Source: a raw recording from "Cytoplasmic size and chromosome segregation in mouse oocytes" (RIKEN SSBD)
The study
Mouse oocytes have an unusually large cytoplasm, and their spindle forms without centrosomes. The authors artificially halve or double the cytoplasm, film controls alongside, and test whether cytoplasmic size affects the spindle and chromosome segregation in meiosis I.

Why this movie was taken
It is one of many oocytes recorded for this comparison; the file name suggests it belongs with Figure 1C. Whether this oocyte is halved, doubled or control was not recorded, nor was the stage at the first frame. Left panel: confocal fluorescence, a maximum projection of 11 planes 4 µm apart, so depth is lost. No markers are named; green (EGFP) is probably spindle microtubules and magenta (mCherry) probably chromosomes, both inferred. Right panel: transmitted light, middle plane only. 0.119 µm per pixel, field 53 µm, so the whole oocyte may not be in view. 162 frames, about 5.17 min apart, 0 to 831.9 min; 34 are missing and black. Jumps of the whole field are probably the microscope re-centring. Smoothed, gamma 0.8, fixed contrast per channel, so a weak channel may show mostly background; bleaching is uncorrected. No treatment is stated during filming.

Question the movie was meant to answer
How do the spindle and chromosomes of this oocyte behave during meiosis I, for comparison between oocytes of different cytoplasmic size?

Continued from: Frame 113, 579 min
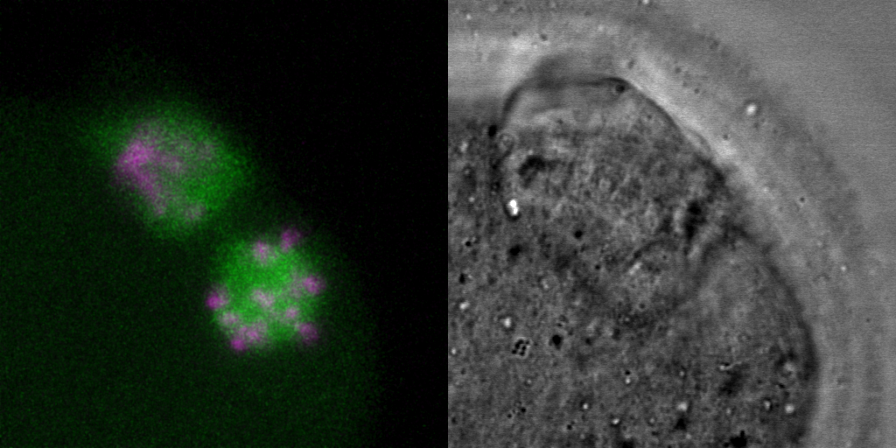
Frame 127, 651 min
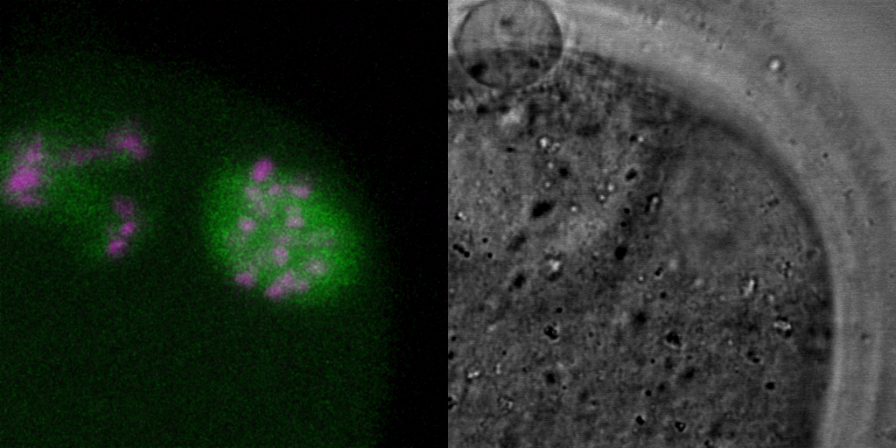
The oocyte is building a bipolar meiosis II spindle while its polar body's chromatin breaks into separate clusters. Around the retained chromosomes, the probable microtubule marker's ball grows from about 13 to 18 µm by 615 min, then elongates obliquely to roughly 19-20 by 15 µm. Its probable dyads first spread around and across the ball, with about 18 distinguishable at 615 min; this is near the expected 20, but overlap still prevents a ploidy count. By 641-651 min they form a loose belt across the long axis, leaving blunt caps largely chromosome-free at both ends. This repeats the first spindle's route in less time, probably because the chromosomes are already condensed and spindle factors active. Tilt may exaggerate the belt.

The spindle stays beneath the cortex, probably held by actin.

The polar body's chromatin resolves into compact clumps, one pair joined by a thin strand, weakening decondensation as the explanation for its earlier dimming. Its microtubules remain diffuse, without an organised spindle. The rounded neighbouring body, probably the smaller bulge, shows no chromosomes.

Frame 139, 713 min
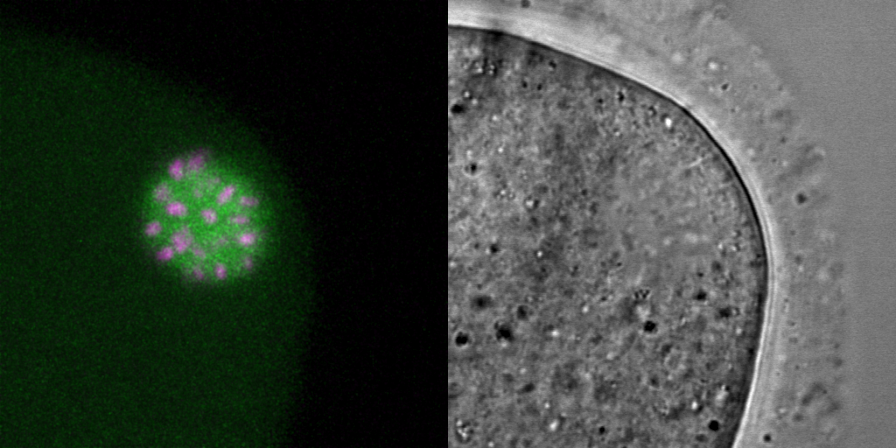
The oocyte has probably gathered its dyads onto a metaphase II-like plate, with the spindle now turned end-on. The probable microtubule marker changes from an oblique oval to a near-circle about 15 µm wide by 672 min and stays so through 713 min, while the two chromosome-free caps disappear from view. About 18-20 well-spaced bodies cover the disc. Many are sharp together in the single transmitted plane at 692 min, which favours a plate over dyads scattered around a ball, as in the first spindle's end-on phase. This disc is narrower than that one, about 15 rather than 19-20 µm, as might be expected with chromosomes halved in mass.

The polar body's chromatin shifts away from the spindle, fades and is lost from view by 713 min, so the cell probably rolled, turning the spindle with it.

The spindle remains about 10-12 µm from the visible cortex, and no chromatids separate. In other work, Emi2 restrains APC/C here until fertilisation, but arrest is not yet demonstrated in this cell.

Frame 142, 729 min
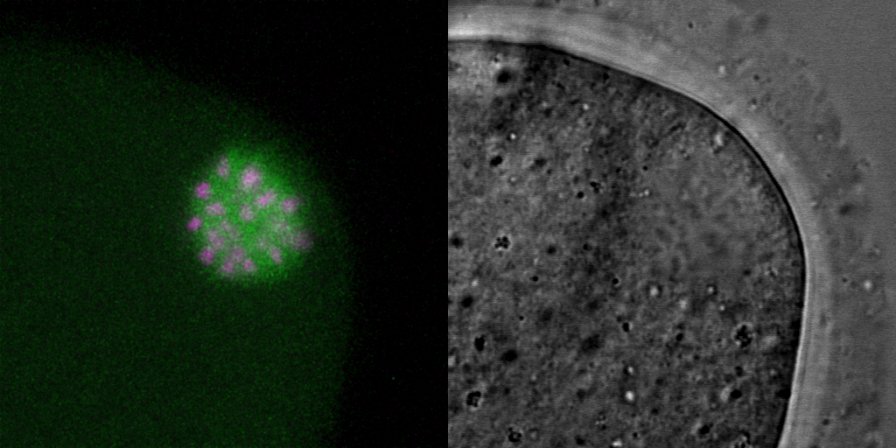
The oocyte is holding its meiosis II spindle in a metaphase-like state, with dyads that keep their neighbours. About 19 bodies can be distinguished at 718 min, near the expected 20, and most match those of 713 min in relative position. The same general pattern is recognisable at 729 min, with no chromatid sets separating. This stability suits dyads held by balanced microtubule attachments on a plate better than chromosomes still being actively rearranged.

By 729 min the cortex-facing dyads blur and dim while several on the opposite side stay distinct, and the probable microtubule marker reaches slightly beyond the chromosomes toward the cortex. The spindle or cell has probably tilted a little, though a focal shift could contribute, since the organelles in the transmitted plane also change. The blurring is not evidence of decondensation or segregation.

The spindle stays about 15 µm wide and 11-12 µm from the visible cortex, so its position is effectively unchanged. This is compatible with metaphase II arrest, but the interval is too short to prove it.

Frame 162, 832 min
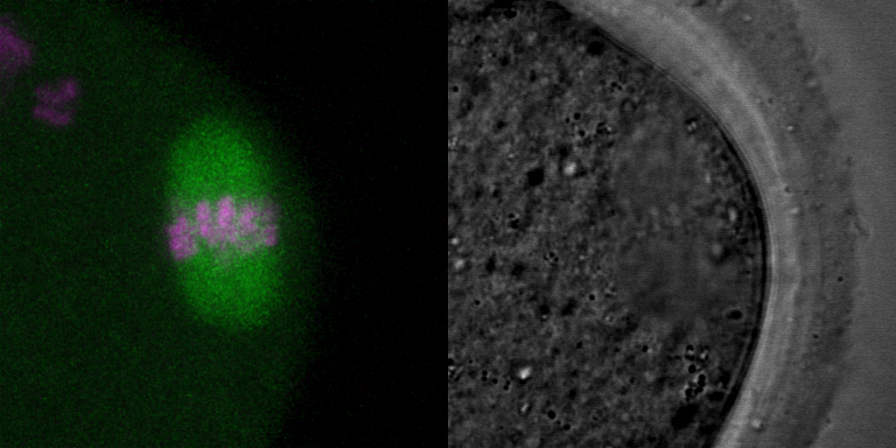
The oocyte ends the movie with a bipolar metaphase II spindle lying beneath the cortex, confirming that the earlier disc was largely its plate seen end-on. Many dyads keep their neighbours through about 780 min while the array foreshortens. Its depth narrows to about 12 µm by 739 min, changes little until 796 min, then falls to about 7 µm, as the probable microtubule marker's outline lengthens from about 17 to 26 µm. Rotation explains these linked changes best, though late congression may contribute.

The polar body's clumps return to view from 749 min, and more of them after 796 min, as the spindle turns, supporting whole-cell rolling over spindle movement alone.

The spindle lies nearly parallel to the visible cortex, its centre still about 10-11 µm away, with broad, blunt, chromosome-free ends. No chromatids separate, about 13 h after nuclear breakdown. This fits metaphase II arrest, known to be maintained by Emi2, but overlap prevents judging whether meiosis I segregated correctly, and the cell's size class was not recorded.

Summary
The oocyte completes meiosis I and reaches a metaphase II-like state. Its prophase nucleus breaks down between 21 and 31 min. Patches of the probable microtubule marker already flank the chromatin at 31 min and strengthen by 47 min while bivalents condense, giving a microtubule ball by 67 min. Without visible focused poles, the ball elongates into a blunt bipolar spindle by 150 min, fitting the acentriolar assembly known from other work, and its centre draws slowly closer to the cortex. Bivalents reach a narrow side-on plate by 444 min, and homologues separate between 465 and 475 min, probably through separase. The cortex first bulges over both sets; the spindle then turns, and by 491 min one set lies in the larger bulge. A furrow, presumably actomyosin-driven, pinches the central spindle until its bright bundle disappears by 574 min. No interphase nucleus forms. The retained chromosomes stay condensed and nucleate a second ball by 574 min, which becomes bipolar by 641-651 min. It turns end-on and returns side-on by 832 min with aligned dyads and no further segregation, compatible with metaphase II arrest.

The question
Partly answered. This oocyte assembles a bipolar meiosis I spindle (47-150 min), holds its bivalents for hours, aligns them (444-465 min, one bivalent 3-4 µm off the plate at the end) and sends one set into a small polar body (475-501 min), with anaphase about 7.2-7.6 h after nuclear breakdown. The two sets carry similar chromosome signal and none is left in the midzone, but some chromosomes trailed at 475-481 min, a faint streak trailed from the polar body's set near 543 min, and overlap prevents counting, so accuracy is unproven. End-on views make the date of first alignment uncertain. Size class was not recorded. The visible cortex, inside a zona, curves with a radius of about 33-37 µm, near that of another zona-enclosed oocyte of this set that divided about 7 h after breakdown; a zona-free oocyte with a 28 µm radius took about 14 h. This makes a halved cell less likely here, but the arc is partial, and three cells cannot make the comparison.

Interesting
The second spindle is narrower than the first, about 15 versus 19-20 µm end-on (672-713 versus 305-346 min) and 14 versus 17 µm side-on (832 versus 444-465 min), yet equally long at about 26 µm. Chromosome mass may set width more than length. Confidence is moderate, since tilt and time also differ; three-dimensional measurements after adding or removing chromatin would test it.

At 475 min the cortex furrows over the midzone and bulges over both chromosome sets, but by 481 min one set sinks inward and only the other enters its bulge. Another oocyte of this set shows the same twin bulges. This resembles the symmetry breaking described at anaphase II, where RhoA-driven furrowing opposes Ran/Cdc42 attraction to the cortex (PMC8448345). The sequence is clear, its cause inferred; imaging active RhoA and Cdc42, or shifting one set toward the cortex, would test whether proximity picks the expelled set. Unlike the collapse reported there, the emptied bulge appears to persist as a rounded body.

After division, the polar body's chromatin forms uneven clumps, one pair joined by a strand (651 min), among diffuse microtubules, whereas the oocyte's dyads build a spindle. Limited spindle factors or early degeneration could explain this. The difference is fairly secure, the cause is not; Cdk1 and caspase reporters, or transferred oocyte cytoplasm, could test it.

